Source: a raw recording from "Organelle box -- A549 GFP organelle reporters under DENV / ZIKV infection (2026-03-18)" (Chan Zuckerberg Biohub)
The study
Live human lung adenocarcinoma A549 cells, each well carrying one GFP-tagged organelle marker, were imaged in 3D every 6 h on a spinning-disk confocal, in two uninfected wells, a Dengue-virus well and a Zika-virus well. Filming began a few hours after virus was added to the infected wells; no dose is given.

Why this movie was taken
It is one field of uninfected control well A4, part of a collection comparing organelle markers with and without infection; it was not chosen for what it shows. Left panel: GFP-tagged ATG101, a marker for autophagosome formation sites, as a maximum projection that may not span the cells' whole depth, reduced in size, gamma 0.7, fixed contrast; the brightest parts can saturate. Right panel: the same field in label-free phase, reconstructed from brightfield, one plane only. No channel reports infection. Scale 0.353 µm per pixel. Only 4 frames, at 0, 6, 12 and 18 h after the first; cells can move, divide or detach unseen between them. Bleaching, drift and focus are not corrected.

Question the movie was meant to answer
How are the ATG101 signal and the shape, number and position of uninfected cells arranged at each time point, and do they change over 18 h, as a baseline for the infected wells?

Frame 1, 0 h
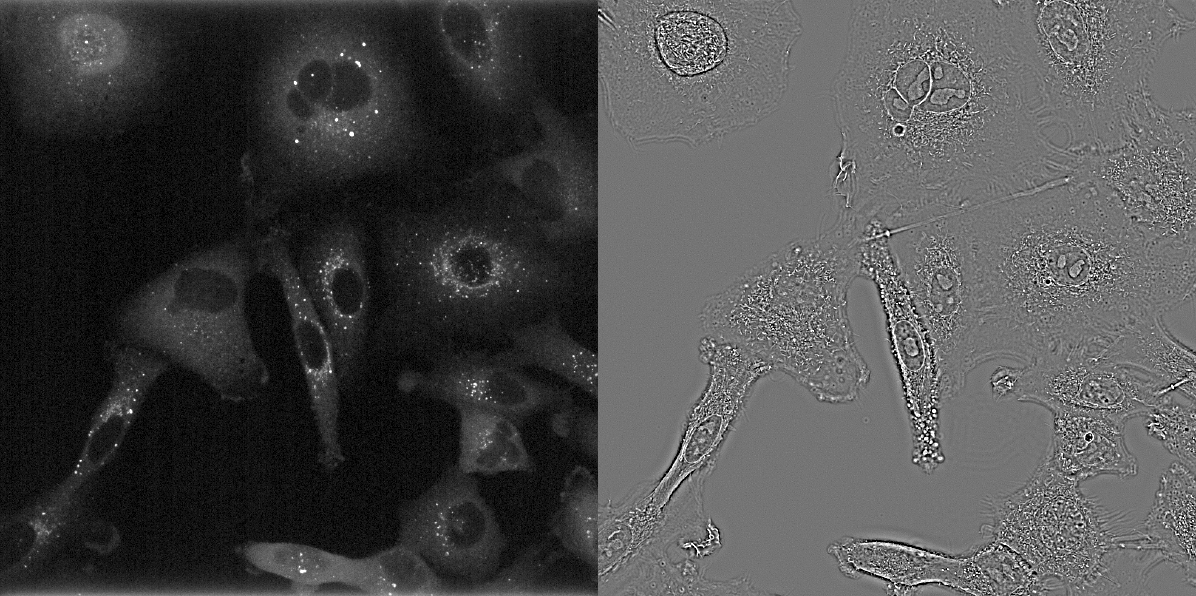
ATG101 is a small subunit of the ULK1 complex, with ULK1, ATG13 and FIP200, which starts autophagosome formation. It pairs with and stabilises ATG13. In other mammalian cells the complex is mostly cytosolic when nutrients are plentiful. Starvation or damaged cargo gathers it into short-lived puncta at the ER, where the isolation membrane grows. Flaviviruses remodel ER and engage autophagy, so these uninfected A549 cells show how much the marker and cell shape vary without virus.

The cells form a sparse, uneven layer with open substrate, mixing broad, flat cells with narrow, spindle-shaped ones. ATG101 fills the cytoplasm as a diffuse pool and is weaker in most nuclei, which stand out as dark ovals. Puncta vary between neighbours: one spread cell rings its nucleus with them, the spindle cells carry them alongside theirs, and the broad cell in the close-up has only a few faint ones. This fits basal autophagy at differing levels, but some bright spots may be ATG101 aggregates or autofluorescent lysosomes, and one frame cannot show turnover.

One large cell holds several nuclear profiles, suggesting multinucleation or a lobed nucleus, with large, bright puncta around them. Another flat cell bears a round, granular body about 25 µm across. Its ATG101 signal is about twice that of the surrounding cell and leaves no dark nucleus inside, so an ordinary interphase nucleus is unlikely. A cell rounding for mitosis, with its nuclear envelope broken down, would look like this; so might a rounded or engulfed cell.

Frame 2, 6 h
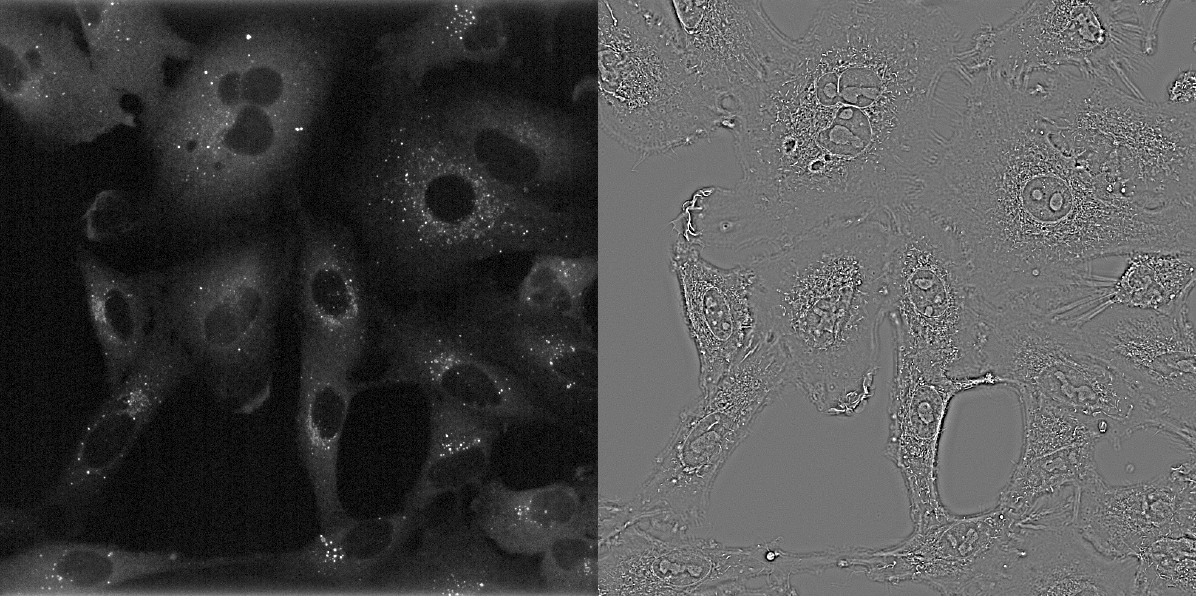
The A549 cells remain spread and motile, rearranging their contacts rather than showing a shared stress response. The spindle cell beside the perinuclear-puncta cell has apparently slid along it, lost its beaded margin and flattened; cells now enclose an oval patch of bare substrate. Actin-driven crawling and spreading probably explain this. Two narrow cells again lie in line at the left, as a pair did at 0 h, but one now occupies substrate that was bare. Either the same pair has crawled about 45 µm together, or the lower cell is the 0 h spindle cell, which stayed put, and the upper one is a newcomer.

ATG101 still combines a cytosolic pool with puncta that differ between neighbours, so basal autophagy remains uneven. In what appears to be the same ringed cell, the tight ring has loosened and puncta spread farther from the nucleus, while the large cell carries fewer big bright ones. After 6 h these need not be the same puncta, so new initiation cannot be separated from redistribution.

That large cell's nuclear profiles have changed arrangement but stay distinct, favouring multinucleation. The granular round body has gone; its corner now holds two spread cells lying side by side with a cleft between them. Division of a mitotic cell would fit, but so would arrival from outside the field, and neither was seen.

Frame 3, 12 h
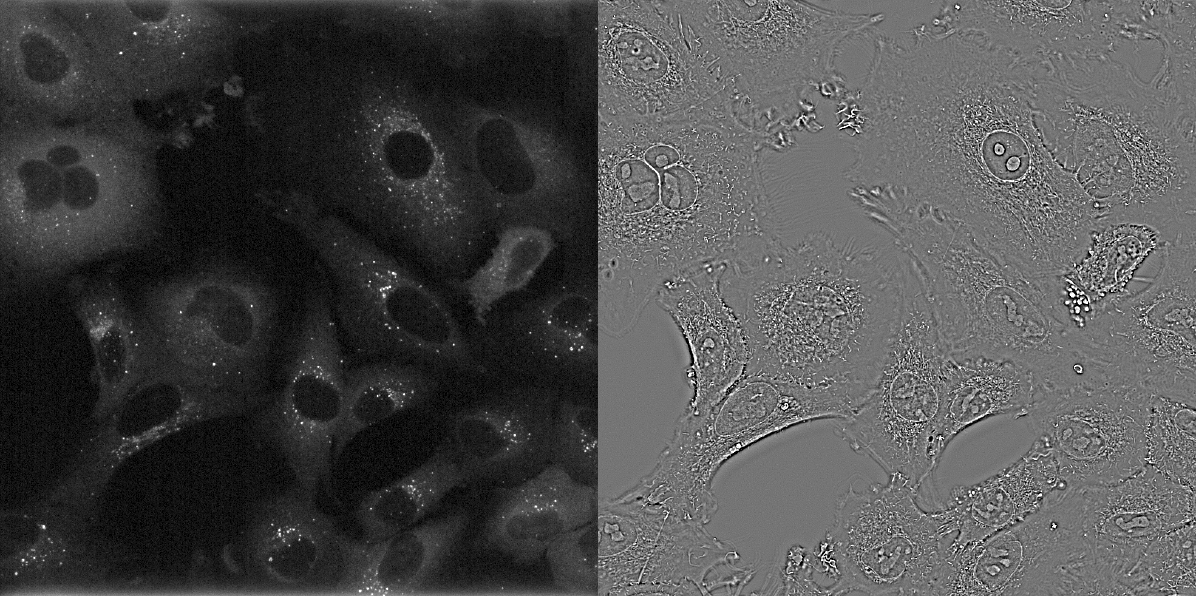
The cells keep crawling and remodelling their contacts. The large multinucleate cell travels farthest, about 70 µm and mostly to the left, while nearby cells move much less and in other directions, so this is migration rather than drift. Bare substrate crossed by fine retraction fibres lies behind it. Its three nuclear profiles travel as a tight cluster in a new arrangement, further supporting multinucleation.

An elongated cell beside the ringed cell, probably followed from 6 h by its long, winding nucleolus, now extends a long process ending in ruffles, probably actin-driven protrusion toward the vacated ground. The oval gap narrows to about half its area, and smooth concave margins around bare patches suggest contractile actin arcs. A compact cell nearby, probably the one with retraction fibres at 6 h, has narrowed and carries a cluster of vesicles or blebs; it may be retracting or stressed, but death is not shown.

ATG101 shows no field-wide shift from cytosol to puncta. The multinucleate cell has lost most of its large, bright puncta while its cytosolic pool remains, a local change whose cause is unknown. The ringed cell lengthens, and its puncta stretch out with it on both sides of the nucleus, probably carried with the cytoplasm as the cell changes shape. The left spindle cell keeps a hazy patch beside its own nucleus, perhaps ATG101 on crowded membranes near the Golgi.

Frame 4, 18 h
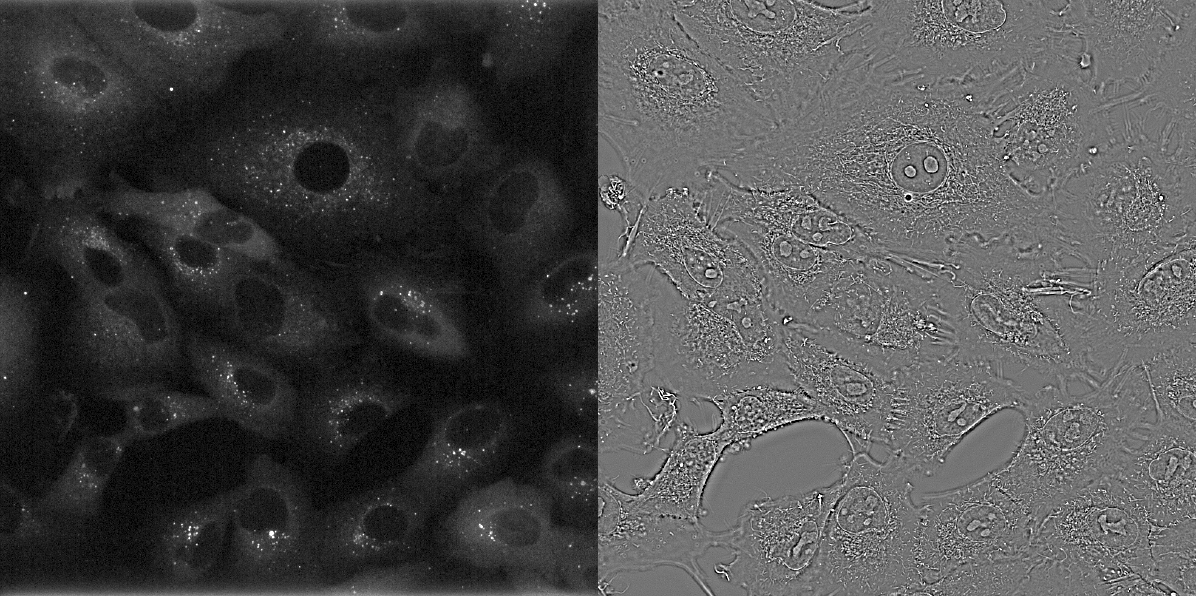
The cells crawl into much of the open substrate and the layer closes up, with neighbours moving in different directions, so this is not drift. Two concave-edged gaps in the lower half still stay open. The ringed cell, recognisable by its two large nucleoli, shifts its nucleus about 30 µm left and spreads over the ground the multinucleate cell vacated. That cell has probably continued out of view: a broad, hazy cell now lies at the left edge, but its nuclei are not visible. The cell that sent out the ruffled process, probably the one still showing a winding nucleolus, has withdrawn it and become short and almond-shaped, so that protrusion did not lead to lasting elongation. More nuclei occupy the field, including a nested pair near the centre-left; immigration or unseen division could explain them. The blebbed compact cell is no longer recognisable, and its fate is unresolved.

ATG101 keeps its cytosolic pool and cell-specific puncta. The ringed cell's puncta still surround its nucleus, now as a broad cloud rather than the tight ring of 0 h, which fits a cell that has spread out. The apparent left spindle cell moves upward by nearly 30 µm with its hazy patch still ahead of the nucleus, fitting the Golgi–centrosome region. Across 18 h, this baseline combines strong motility and uneven puncta with no sustained, field-wide ATG101 recruitment.

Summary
ATG101 belongs to the ULK1 complex, which in other mammalian cells is mostly cytosolic and gathers at the ER to start autophagosomes. At 0 h these uninfected A549 cells form a sparse layer. Each has a diffuse ATG101 pool, usually weaker in the nucleus, plus puncta that vary from almost none to a perinuclear ring. This fits uneven basal autophagy, although puncta alone do not measure flux.

By 6 h the cells have rearranged their contacts, and the multinucleate cell carries fewer large puncta. By 12 h that cell has migrated about 70 µm, leaving retraction fibres, and has lost most of its large puncta, while a neighbour extends a ruffled process. By 18 h that process has probably been withdrawn, the cells cover most of the bare substrate, and the probable ringed cell has spread into the vacated ground. Its puncta form a tight ring at 0 h and a looser cloud on all sides of the nucleus afterwards, stretched along the cell at 12 h. The ATG101 pattern changes within cells, with no shift shared across the field.

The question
The movie answers this partly. All four frames show a cytosolic ATG101 pool with cell-specific, mostly perinuclear puncta, and no sustained field-wide recruitment: puncta hold roughly 5 to 6% of the cell signal throughout, against about 13% in the ringed cell and 3% in a broad neighbour at 0 h. Cell arrangement does change. By rough count, about 17 cells at 0 h become about 21 at 6 h, 22 at 12 h and 27 at 18 h, edge cells included. Bare substrate shrinks from over a quarter of the field to a few per cent, and shapes and neighbours change at every interval. The 0 and 18 h frames show the closing layer best; 6 and 12 h show the multinucleate cell's migration. Immigration and division cannot be separated, many identities are uncertain, and puncta turnover is invisible at 6 h spacing. Bleaching and focus prevent firm intensity comparisons. Two other uninfected fields, one from each control well, also fill in without a field-wide rise in puncta, but a few fields cannot define normal variation for the infected wells.

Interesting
1. The multinucleate cell stays motile, with its separate nuclear profiles clustered but rearranged at 0, 6 and 12 h, while its large puncta dwindle. It could come from failed cytokinesis or fusion. Multinucleation is likely; its origin is unknown. DNA and membrane labels filmed every few minutes would test this, and matter because multinucleate cells occur here without virus; other uninfected fields also hold cells that appear to have two or more nuclei.

2. Puncta differ more between neighbours than over time across the field, and often gather beside one side of the nucleus. This may reflect local nutrient or cell-cycle state, reporter level, or crowding near the Golgi. The heterogeneity is clear, its cause is not. FIP200 or WIPI2 co-labelling, a Golgi marker, and starvation or ULK1 inhibition would separate initiation sites from aggregates or lysosomes.

3. The granular round body at 0 h, roughly 25 µm across and about twice as rich in ATG101 signal as its surroundings, is gone by 6 h, when two spread cells occupy that corner. With no dark nucleus inside, it is unlikely to be an interphase nucleus; it could be a mitotic cell that divided, or an engulfed or rounded cell. Confidence is low to moderate; a histone reporter and faster imaging would decide.

